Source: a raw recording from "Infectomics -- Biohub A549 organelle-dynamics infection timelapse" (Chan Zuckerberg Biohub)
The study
Live A549 human lung adenocarcinoma cells carrying fluorescent reporters were filmed in 3D on Mantis, a combined label-free and light-sheet microscope, as an uninfected control or with Dengue or Zika virus (each MOI 5). With this marker, 81 fields were filmed per condition, one well each.

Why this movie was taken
It is one of the Dengue fields (well B3) in a collection on organelle dynamics during infection; it was not chosen for what it shows and may be uneventful. Left: fluorescence, green = CAAX-mScarlet (plasma membrane), magenta = H2B-IFP (nucleus). Right: label-free phase of the same field, one plane. No channel reports which cells are infected. 11 frames, 120 min apart, from 5 h to 25 h after infection (taking the archive's 'hours post perturbation' as the first frame); 0.260 µm per pixel. Fluorescence is a projection that may not span the cells' whole depth, reduced in size, at gamma 0.7 and fixed contrast; the brightest parts can saturate. Bleaching, drift and focus are not corrected. Fields of one well can overlap, so they are not independent replicates.

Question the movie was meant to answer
What, if anything, changes in the cells' membranes, nuclei, shape and number over this period in the Dengue well, and does it differ from the uninfected and Zika wells?

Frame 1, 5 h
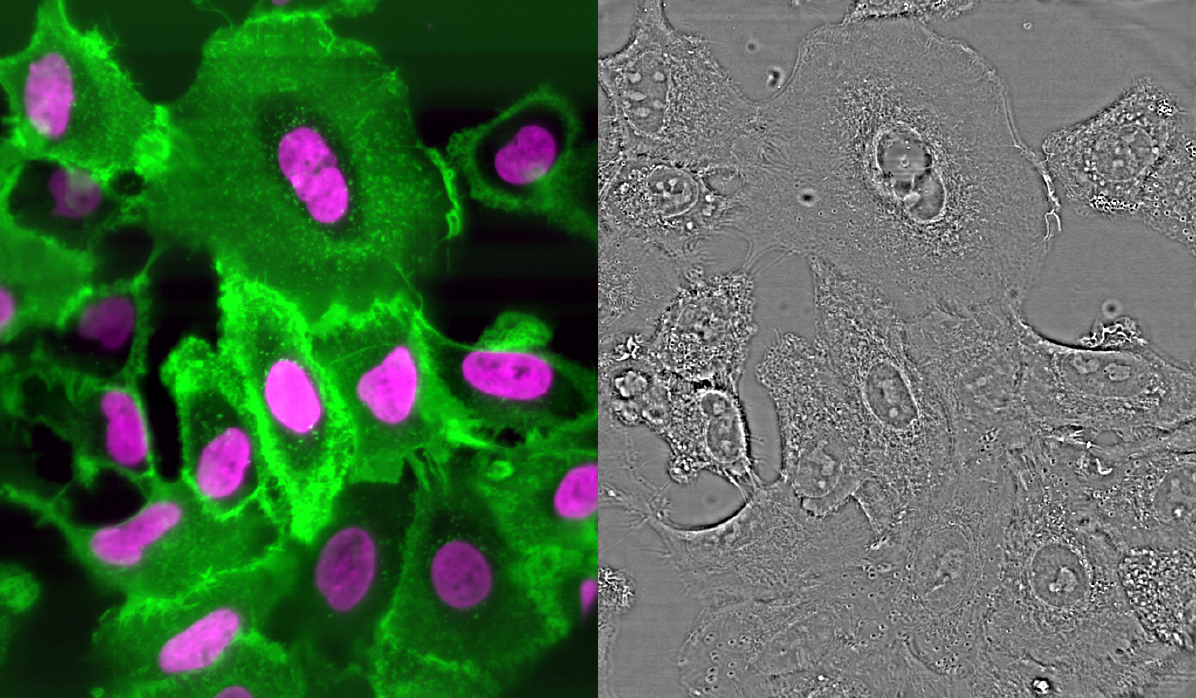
These are A549 lung epithelial cells, a spreading, dividing carcinoma line that crawls on ruffling lamellae and makes loose contacts with neighbours. CAAX-mScarlet is held by its lipid tail in the inner leaflet of the plasma membrane and, as puncta, probably on endosomes; H2B-IFP is built into chromatin, so it reports nuclear shape, condensation and division. From other work, dengue enters by endocytosis and copies its RNA on remodelled ER membranes in the cytoplasm, releasing most progeny only after about a day. At 5 h cells should therefore be at the entry-to-early-translation stage, and the movie asks whether later replication alters shape, membranes, nuclei or survival. Nothing here shows which cells are infected.

The cells now look mostly healthy and in interphase: chromatin is smooth, nucleoli are clear in phase, no nucleus is condensed into a mitotic plate or fragmented, and membranes end in ruffles and fine fibres. The layer is incomplete, with open substrate to move into. One very large, thinly spread cell carries two abutting nuclei or a deeply lobed one, probably from a failed division and common in this line. Reporter levels differ widely between neighbours, more likely through expression than infection. Rounded bodies beside one narrow cell may be blebs or debris.

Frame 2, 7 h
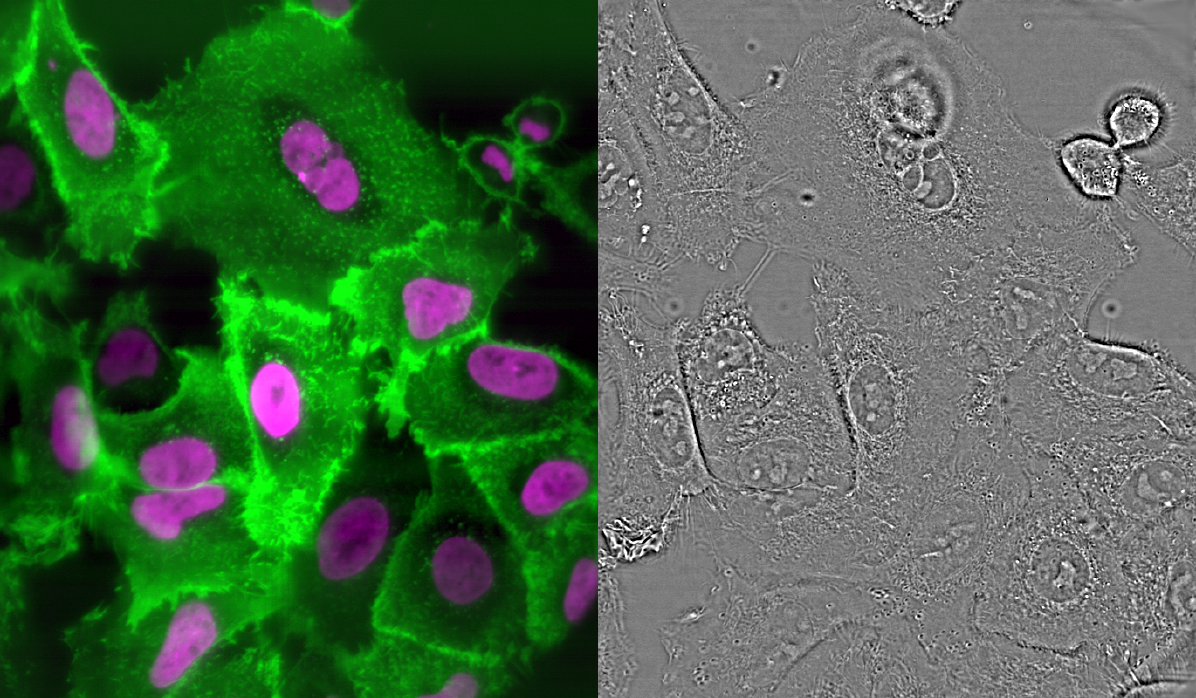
One cell has just divided. Where a single interphase nucleus sat beside the giant cell at 5 h, two small, rounded daughters now touch, each holding a compact chromatin mass and outlined by a thin CAAX rim. The pairing and rounding fit late mitosis or cytokinesis better than death. The entire mitosis fell between frames, so this cell, infected or not, was still cycling.

Elsewhere the layer is rearranging by crawling. The cell left of the brightest one moved into the gap and spread, so its nucleus now abuts a neighbour's across a CAAX-marked contact. Another cell climbed toward the giant cell with broad ruffles, probably actin-driven. The giant cell remains flat with cleft or paired nuclei; an out-of-focus body in phase, without an obvious H2B counterpart, probably lies above it. Remaining chromatin looks interphase, so no clear cytopathic effect has appeared, and such motility needs no viral cause.

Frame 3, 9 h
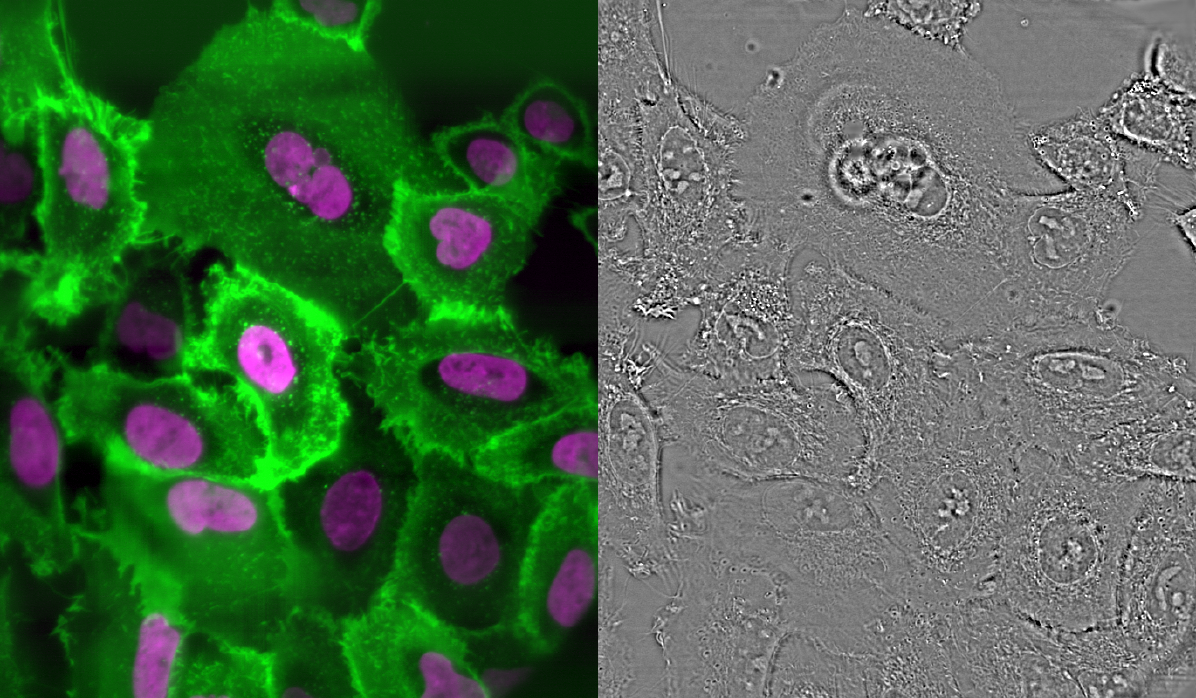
The recent division has succeeded: both daughters have flattened, re-adhered and decondensed their chromatin. Their compact H2B masses are now broader, smoother interphase nuclei, and each cell has a spread CAAX outline, which supports cytokinesis rather than death.

Crawling continues to remodel the layer. The brightest CAAX cell has pulled in its long sheet and become compact and polygonal, pressed against its left neighbour along a strongly labelled border that may be overlapping membrane. CAAX puncta are clearer around its nucleus, probably endosomes or Golgi-derived carriers, though its new shape could also expose them better. The cell with the indented nucleus moved toward the daughters, and a thin CAAX strand behind it is probably a retraction fibre.

Over the giant cell's nuclei, the phase body now resolves into clustered round structures without matching H2B or CAAX outlines. They could be rounded cells or a remnant lying above the fluorescence projection, or vacuoles in the giant cell itself. Its nuclei remain intact, and one such cell is not evidence of dengue cytopathology.

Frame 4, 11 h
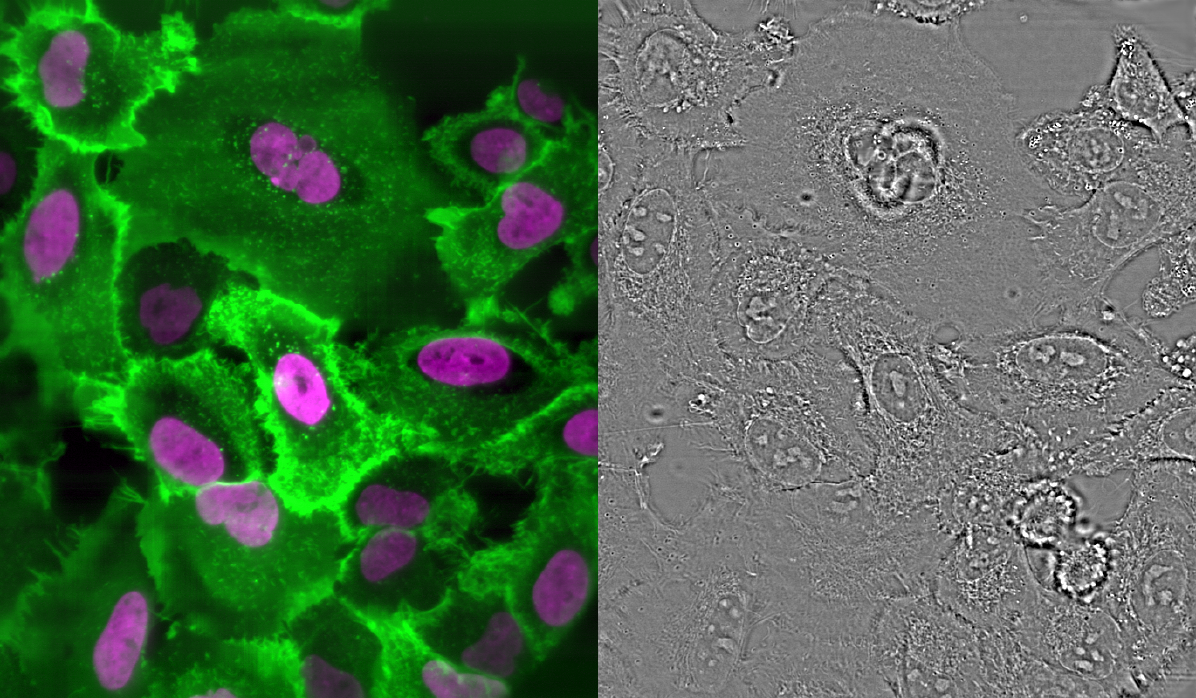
Two neighbouring cells are dividing or have just divided. The dimly labelled nucleus below the brightest cell has been replaced by two smaller, similarly dim nuclei separated by a thin CAAX border. Together they carry nearly the same total H2B as the nucleus they replaced, as expected of sisters sharing one parent's chromatin. The other dim nucleus beside it has vanished from H2B, and in its place phase shows two touching, rounded, granular bodies. Paired rounding where one nucleus was lost suggests daughters late in mitosis, lifted above the fluorescence projection. Rounded dying cells remain possible, and whether they re-spread should decide.

The brightest cell is elongating again, probably by actin-driven protrusion, and has loosened its broad contact with its left neighbour. That neighbour now presses against the cell below, whose folded nucleus has become more bent, probably through crowding.

In the giant cell, small round H2B bodies persist beside the cleft, probably micronuclei or nuclear blebs, which would support a faulty division. Otherwise chromatin remains intact, with no widespread cytopathic change.

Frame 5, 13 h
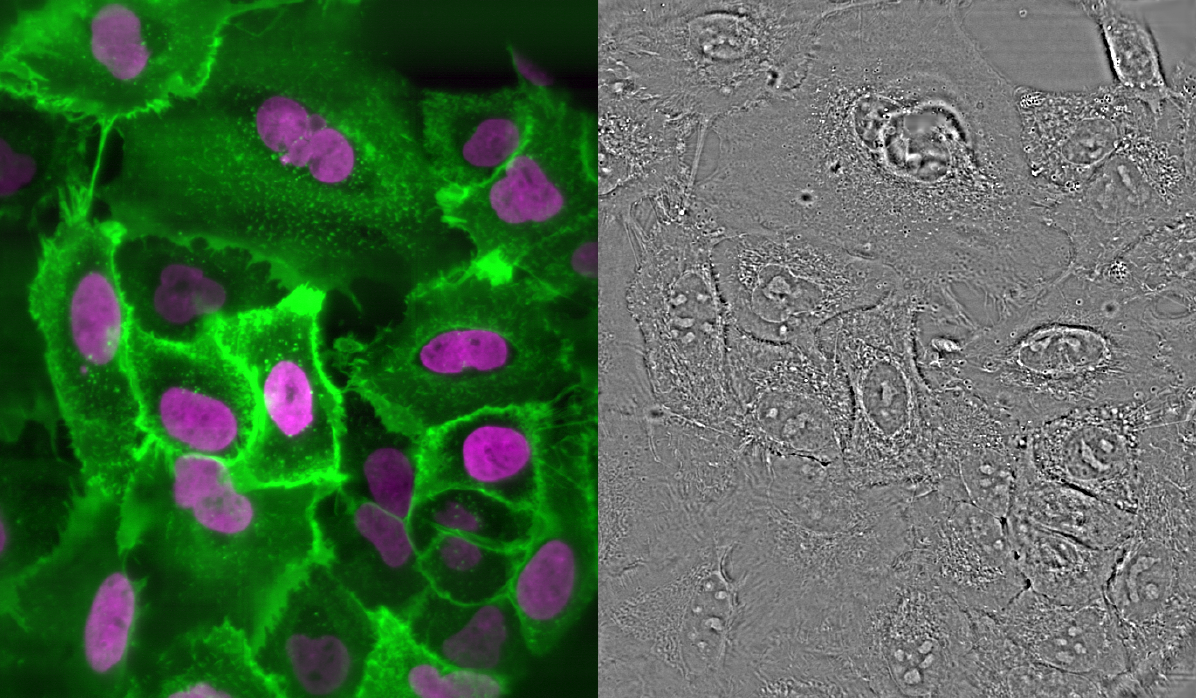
The two rounded bodies seen in phase at 11 h were most likely mitotic daughters, not dying cells. In their place sit two small, flattened cells with intact, dim H2B nuclei, and a straight CAAX border separates them. Rounding up probably lifted them out of the fluorescence projection, and they have since re-spread. The dim pair beside them is still intact too, so division continues in this well, although nothing shows whether these cells are infected. A brighter-nucleus cell has crawled in to border the new daughters.

Around the brightest cell, ruffled sheets have been withdrawn and neighbours have closed ranks, replacing loose edges with straighter CAAX-rich contacts. This is probably epithelial-type adhesion as the cells crowd together. The long cell to the left has moved toward this group, leaving a taut CAAX strand to the upper cell, probably a retraction fibre. The dim and folded nuclei are more deeply lobed, perhaps from compression. In the giant cell, the phase bodies have rearranged, but its chromatin is intact; no widespread cytopathic change is visible.

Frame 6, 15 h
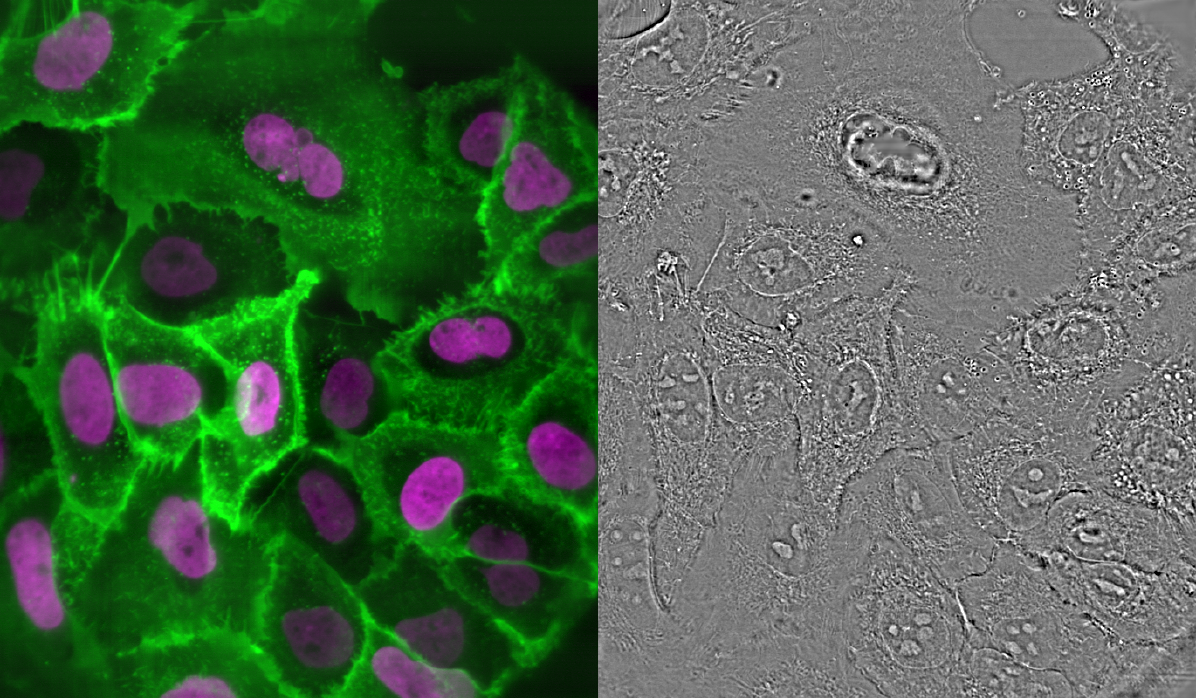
The dim pair first seen at 11 h is separating, which strengthens the view that these are viable cells, probably sisters. Their nuclei touched at 13 h and now lie well apart, smooth and oval, with the brighter-nucleus neighbour spreading toward the space between them. The other young pair still shares a CAAX border, but both cells are flatter in phase and have clear nucleoli, as expected of cells re-entering interphase.

Crawling dominates elsewhere. The long cell has moved down along its neighbours and trails short retraction fibres; its taut link to the upper cell is no longer visible. The brightest cell sends out a CAAX-rich process between its neighbours. The dim and folded nuclei have become less lobed as the cells shift, so that deformation was reversible and probably mechanical rather than viral damage.

Over the giant cell, the phase structures now form one oval rim around the intact nuclei. The rim has no H2B or CAAX counterpart and has changed shape at every time point, so rounded cells or a remnant lying above the projection explain it at least as well as vacuoles inside the cell. No cell death is evident.

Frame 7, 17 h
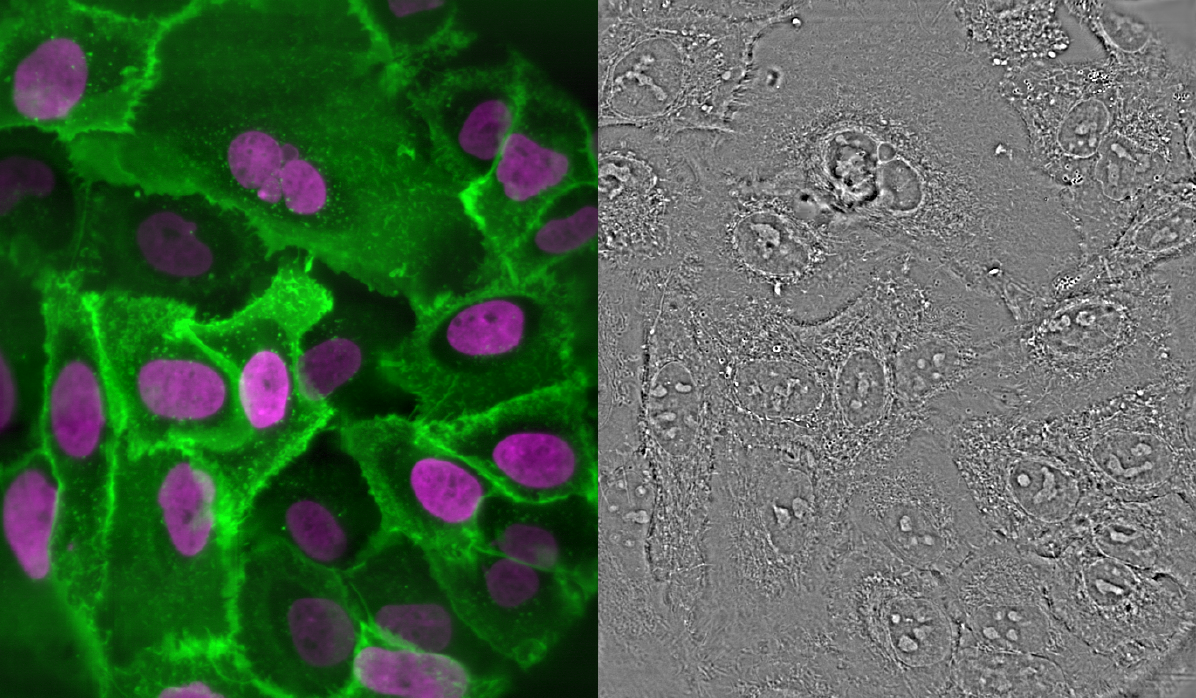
Crawling and crowding dominate this interval. The brightest cell has widened its narrow process into a ruffled, CAAX-rich fan reaching toward the giant cell, probably a lamella driven by branched actin. It has also spread downward, and CAAX signal now covers part of the nuclei below and to its right, so these cells probably overlap rather than simply abut. The long cell at the left has narrowed between its neighbours. Cells entering from above now occupy the open substrate beside the giant cell.

The formerly folded nucleus is a smooth oval, again fitting reversible mechanical deformation.

In the giant cell, phase now outlines two separate nuclei with a small round body between them, matching H2B and strengthening the binucleate, micronucleated reading. The dark phase body has shifted to cover only one of these nuclei, toward the dim-nucleus neighbour, and still has no H2B or CAAX counterpart. It therefore probably lies above the cell, perhaps as rounded cells, rather than belonging to it.

No mitosis, chromatin condensation or death is visible, and nothing points specifically to dengue.

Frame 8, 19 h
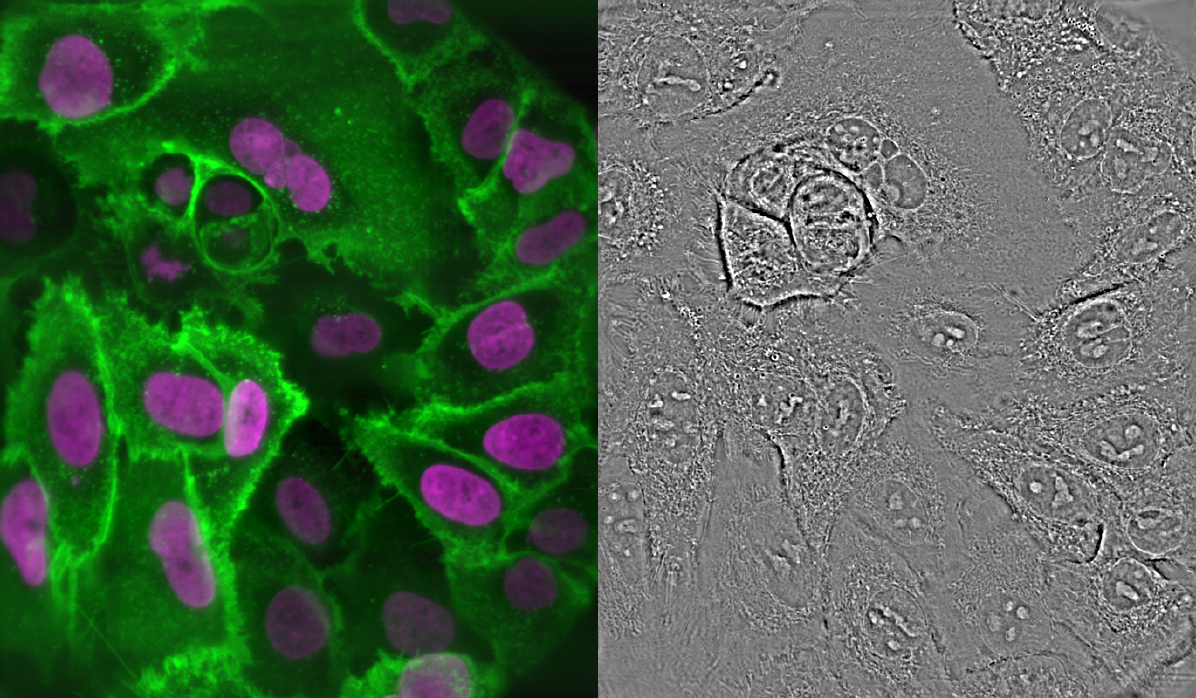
Cells that lay above the layer are probably settling into it. A raised cluster now sits beside the giant cell, divided in phase into three compartments meeting at a Y-shaped junction, while the dark body that covered the giant cell's nucleus has gone. In H2B the cluster holds three small, smooth bodies (one bright, one dim, one only faintly caught) and a jagged, clumped chromatin mass. One CAAX ring encloses the two dim bodies with a membrane band between them, probably a new border between sisters. The single dim nucleus here at 17 h cannot supply all of these, and the surrounding nuclei are still in place. Some of the cells therefore probably came down from above the projection, where the rounded daughters of 11 h were also invisible in H2B.

The jagged mass is probably the dim cell in mitosis: its interphase nucleus is gone, and the mass is about 1.4 times as dense in H2B. Early death remains possible.

Elsewhere the brightest cell has withdrawn its fan, so that lamella was transient. The dim-nucleus cell beside it has slid into the space toward the giant cell, and the long left-hand cell has broadened again. The giant cell's two nuclei persist. None of this identifies a dengue effect.

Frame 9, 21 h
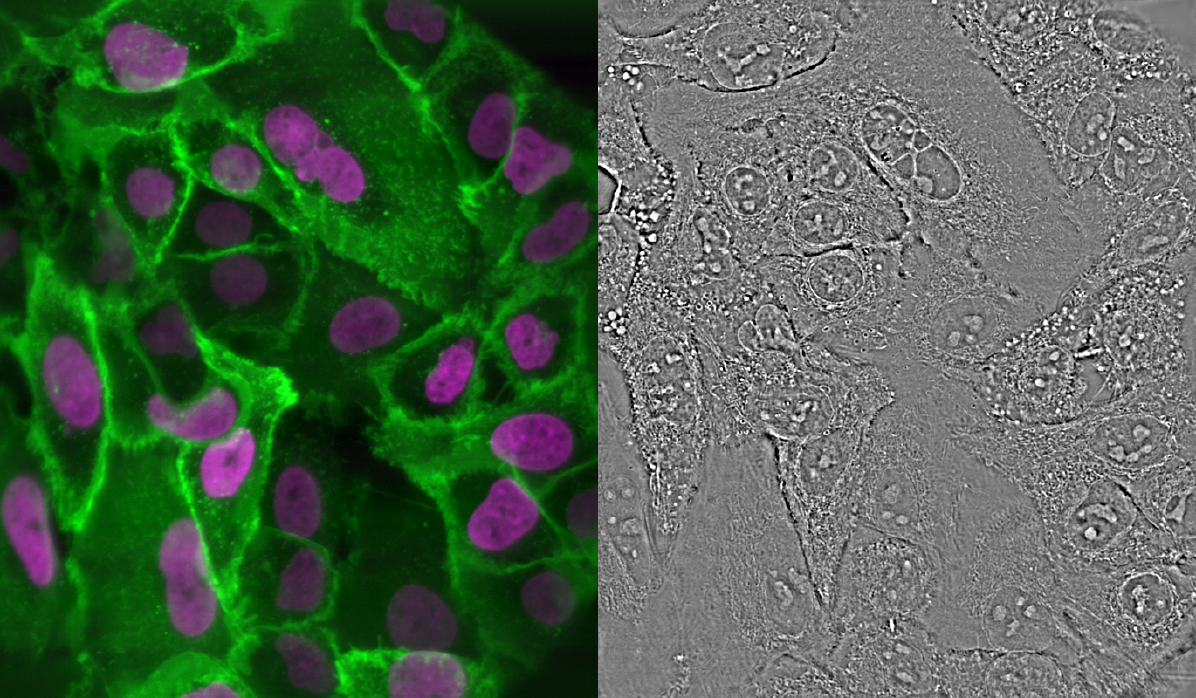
Several cells have divided, and the raised cluster has joined the layer. It has flattened into four cells with round, smooth nuclei: two brighter in H2B, and two dim ones sharing a straight CAAX border. Total H2B is nearly matched within each pair, and the bright pair carries about twice as much as the dim one, so these are probably two sets of sisters from two parents. Neither parent was visible in H2B at 17 h, which again fits cells that had rounded up above the projection. The jagged chromatin of 19 h has been replaced by two dim, lobed nuclei on either side of its former place. Together they carry about nine-tenths of the H2B of the dim nucleus seen at 17 h, so that cell probably completed an ordinary bipolar mitosis.

At right, one nucleus has become two small ones, with a bright phase bar between them that is possibly a midbody. A dim cell near the bottom has probably divided too.

The nucleus beside the brightest cell is now a crescent, probably indented by one of the lobed daughters pushing in. Refractile granules have become conspicuous in cells at both sides, possibly lipid droplets, vesicles or small surface blebs; focus may contribute, and they are not specific to dengue. No clear death is visible.

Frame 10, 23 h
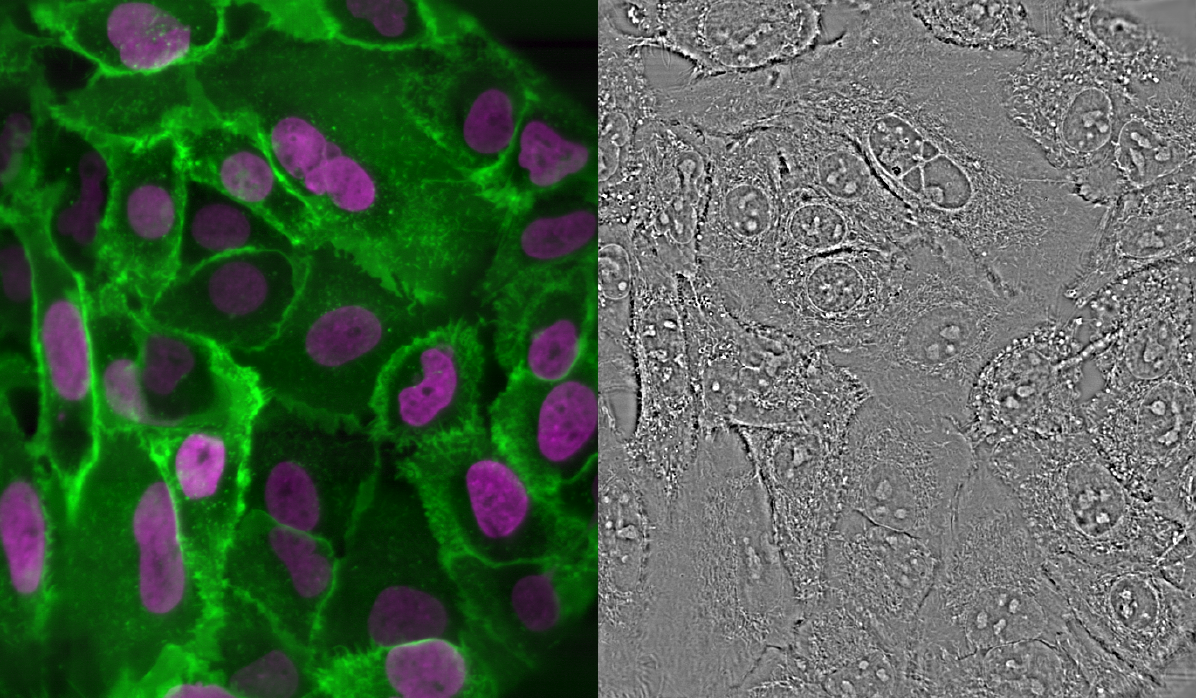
The daughters that formed at the right by 21 h are moving apart but probably remain joined. Their nuclei are larger, one is now kidney-shaped, and the short phase bar between them has become a long strand. A stretched intercellular bridge awaiting abscission fits this better than debris and supports that division. The sisters below the giant cell also stay viable, with smooth nuclei and a now curved shared border as the lower one spreads.

The crescent nucleus beside the brightest cell has swung round to cup one side of a rounded, CAAX-poor space holding the dim nucleus, and CAAX-rich cytoplasm now surrounds more of it. Simple indentation, proposed at 21 h, may understate this: one cell may be engulfing its neighbour, as in entosis. However, phase shows no clear vacuole boundary, so close overlap in the projection is equally possible. The dim nucleus is intact, neither shrunken nor fragmented.

The giant cell's nuclei persist. No clear death or dengue-specific change appears.

